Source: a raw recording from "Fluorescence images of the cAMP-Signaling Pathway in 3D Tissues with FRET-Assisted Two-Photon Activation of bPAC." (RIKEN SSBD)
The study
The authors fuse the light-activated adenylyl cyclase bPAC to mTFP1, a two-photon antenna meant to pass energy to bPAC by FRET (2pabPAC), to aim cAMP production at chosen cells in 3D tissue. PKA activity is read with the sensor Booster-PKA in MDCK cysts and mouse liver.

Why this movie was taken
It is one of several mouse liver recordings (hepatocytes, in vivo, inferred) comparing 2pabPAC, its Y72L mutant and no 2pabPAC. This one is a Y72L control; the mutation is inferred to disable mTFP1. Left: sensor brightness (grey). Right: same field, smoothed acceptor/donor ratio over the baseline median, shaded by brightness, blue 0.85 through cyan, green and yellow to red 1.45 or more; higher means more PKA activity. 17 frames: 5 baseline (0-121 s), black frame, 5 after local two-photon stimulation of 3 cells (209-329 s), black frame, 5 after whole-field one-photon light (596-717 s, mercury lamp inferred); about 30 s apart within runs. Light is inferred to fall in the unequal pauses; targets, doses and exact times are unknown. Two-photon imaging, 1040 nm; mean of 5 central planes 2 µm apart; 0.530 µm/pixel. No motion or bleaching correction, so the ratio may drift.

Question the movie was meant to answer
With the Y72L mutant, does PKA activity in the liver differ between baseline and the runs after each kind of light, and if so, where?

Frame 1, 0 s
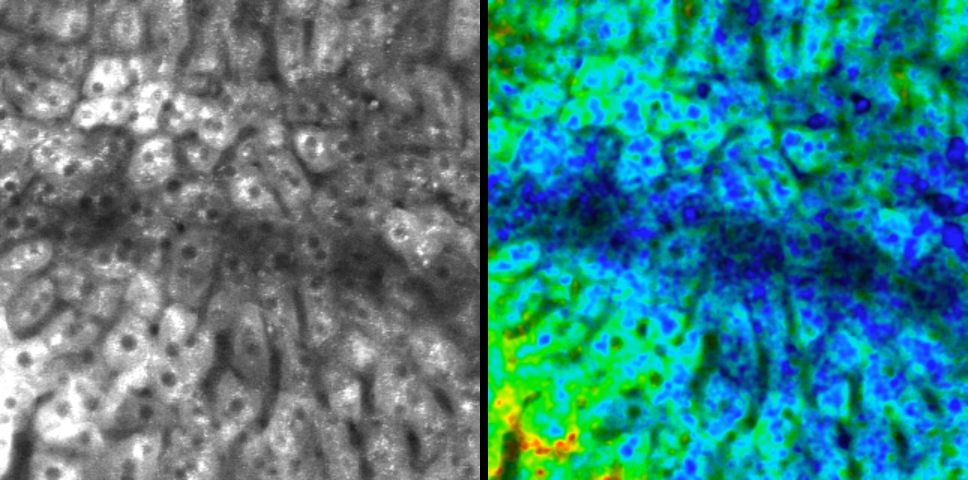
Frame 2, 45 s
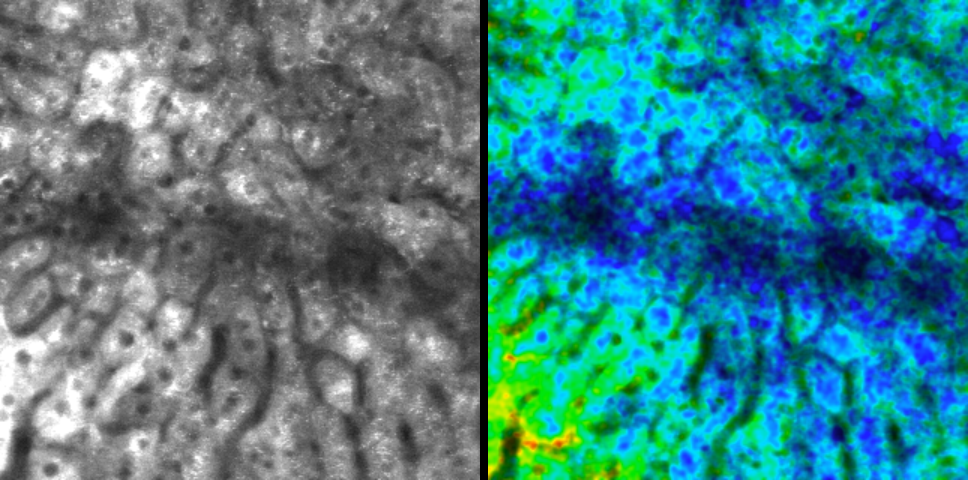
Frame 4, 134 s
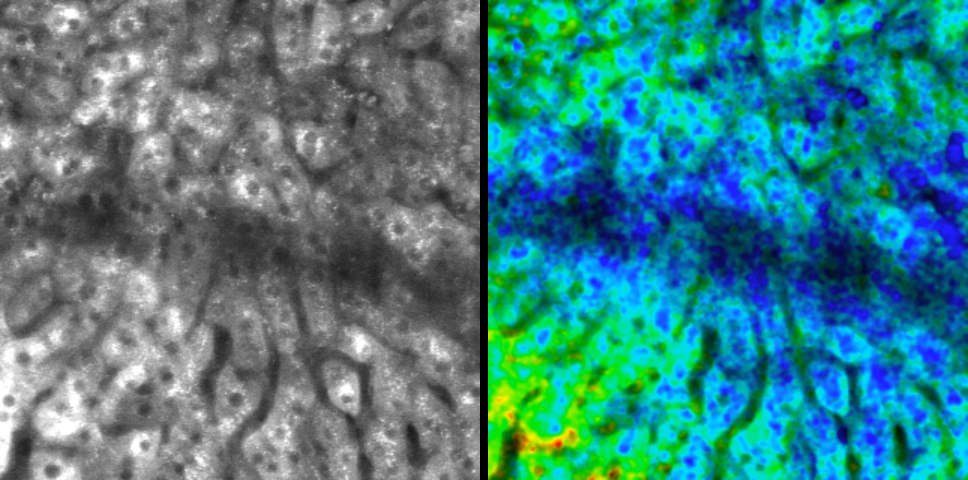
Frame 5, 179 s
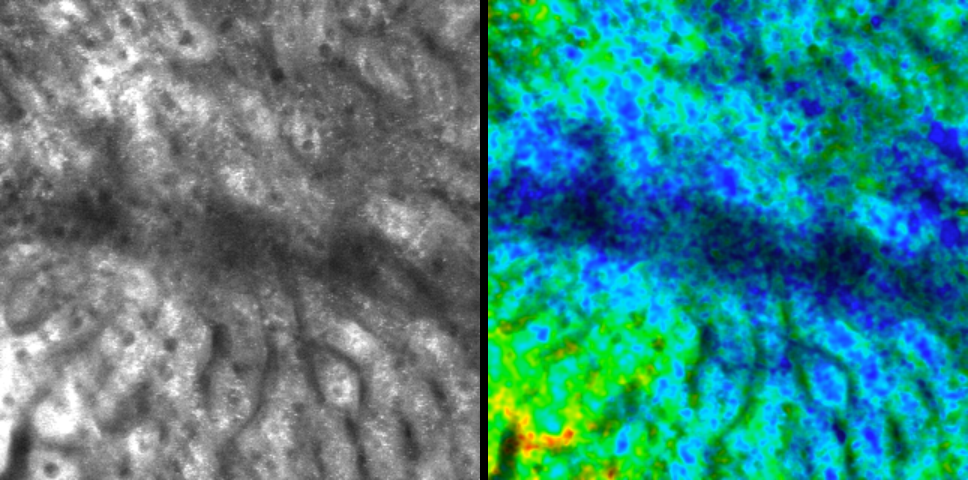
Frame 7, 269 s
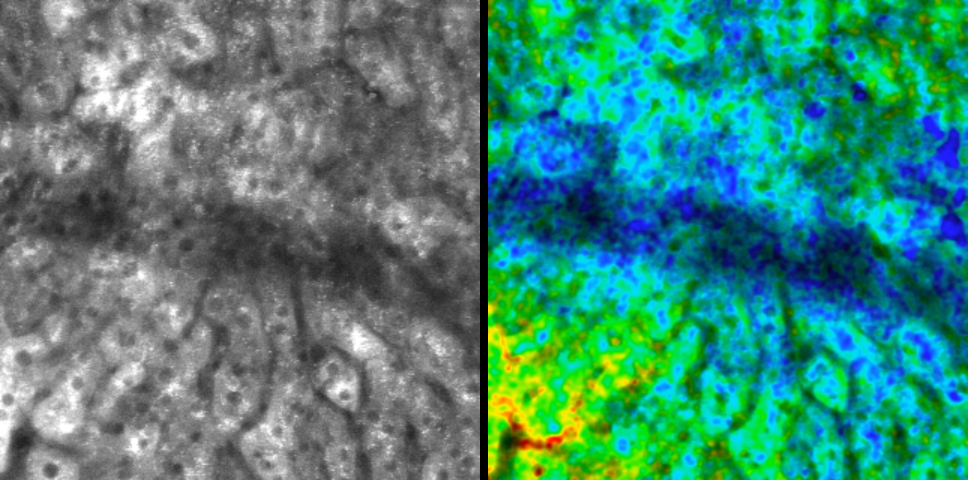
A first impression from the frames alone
A square-cornered block of bright hepatocytes barely answers one-photon light while its neighbours respond strongly. Seen: the patch's upper right corner is faintly present in baseline. It is sharpest at 403-448 s and again after whole-field light, when cells just outside reach high ratios and those inside rise only about 5% (earlier measurement), close to the lamp step without 2pabPAC. The edge shifts with the liver. Inference: earlier scanning of a rectangle, perhaps a zoomed or stimulation scan, may have bleached a sensor fluorophore, inactivated bPAC or injured the cells. If so, the light dose used to find or target cells could itself silence the tool or sensor. This would also matter for two-photon negatives if targets lie in pre-exposed tissue.

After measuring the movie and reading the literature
Liver patch barely answers light; cause is open
In one mouse liver movie a roughly square group of cells really does barely respond to whole-field light, but similar weak patches with irregular outlines in sister movies make uneven amounts of the light tool a likelier cause than damage from an earlier scan, which was not ruled out.

No test of cause could be run: tool expression, raw channels and the scan log are missing. What follows is what the pixels show, then an inference.

After whole-field light most of this liver field raises its PKA signal although it carries the Y72L mutant. One group of hepatocytes above the dim band barely does: 6% at frame 13 against 26% farther right, in the lowest 1% of same-sized boxes. Clipping and motion do not explain it. Beside it lies a dim corner with nearly vertical and horizontal sides, present in 15 of 15 image frames and moving with the tissue. In the ratio after the lamp the whole patch looks roughly square, about 54 by 42 um.

Does the weak response follow the square? Only loosely. A ratio step lies near the brightness corner, which favours the first reader. But relative to baseline the response also stays low in the strip outside the right edge (9%, 7th percentile of boxes) and recovers only about 40 pixels away. Above the top edge it climbs gradually. The darker area below responds fully (1.23), though it may lie outside the square, since the brightness edge is weak in between.

Sister movies offer an ordinary explanation. In 4 of 4 opened movies with the tool, some tissue responds weakly: larger areas in three and one sharply outlined cell in the fourth, which rises 5% among neighbours rising about 33%. The patch is close to the control without 2pabPAC (median 1.025). A square-cornered weak patch appears in 0 of 5. Uneven gene delivery would produce such mosaics; hydrodynamic injection reaches about 40% of hepatocytes (PMC4588196), but the route used here is unknown. I put uneven expression at 60%, an earlier scan at 20% and both together at 10%. The matching gains of automatically found patches are weak support, because the search threshold partly sets them.

Averaging five planes and smoothing the ratio can blur boundaries and mix cells at different depths, so part of the intermediate strip could come from that. It would not be expected to make a right-angled corner that moves with the tissue, but raw planes were not available.

A straight vertical ratio edge also appears in the no-2pabPAC movie; nothing responds there, so it says only that straight edges can occur without the tool. The record does not address this and the source paper was not found. Raw donor and acceptor images, tool fluorescence, the scan log, and forskolin or glucagon at this site would decide the matter. Until then the safe statement is narrow: one patch, in one movie, responds weakly, and part of its outline is straight.

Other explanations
1. Earlier rectangular scan that disabled the tool, bleached the sensor or injured cells: about 20%. For: square-looking block with a corner that follows tissue, lower brightness in the corner and slightly lower baseline ratio. Against: weak response outside the right edge and above the top edge; cells left of the corner are as bright as tissue outside (0.50 vs 0.46 far right), so sensor loss is not general; no scan log.
2. Both together (faded corner over a low-expression group): about 10%.
3. Local cell state or shading: about 7%. Against shading: the much darker area below responds fully.
4. Image processing: about 3%. Registration leaves the result unchanged. Averaging of 5 planes over 8 um and ratio smoothing can mix cells at different depths and soften boundaries, so the intermediate strip could partly be mixing; lateral smoothing of a few pixels is unlikely to make a 40-pixel shift. They would not be expected to create one right-angled corner that follows tissue, but raw planes were not available to check.

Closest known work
PMC4588196 (opened, passages): about 40% of hepatocytes are transfected after one hydrodynamic injection. Same: mosaic liver gene delivery. Differs: no light tool or PKA readout; the delivery route in this dataset is unknown.
PMC5607329 (opened, passages): different photobleaching of a sensor's fluorophores gives false FRET changes. Same: bleaching could shift a ratio. Differs: cultured cells, other fluorophores, no rectangle.
PMC8522238 (opening only): bPAC as a blue-light cAMP tool.
Left as new: only the single square-looking outline, whose cause is untested.

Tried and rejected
Whole-field survey of edge angles: no clear excess of axis-aligned edges in the main movie, but tissue texture dominates it, and it was not shown to detect a known rectangle, so it counts for nothing either way. No-2pabPAC movie: ratio falls 1.06 to 0.97 over x 290-330, gain flat; cannot test silencing. Bounding-box fill of low-gain regions: 0.32-0.87 in sister movies, 0.39 for this one; shape alone does not separate the explanations. My first reading used the normally responding dim area below as strong evidence against a scan; I withdrew that because the edge is not continuous.

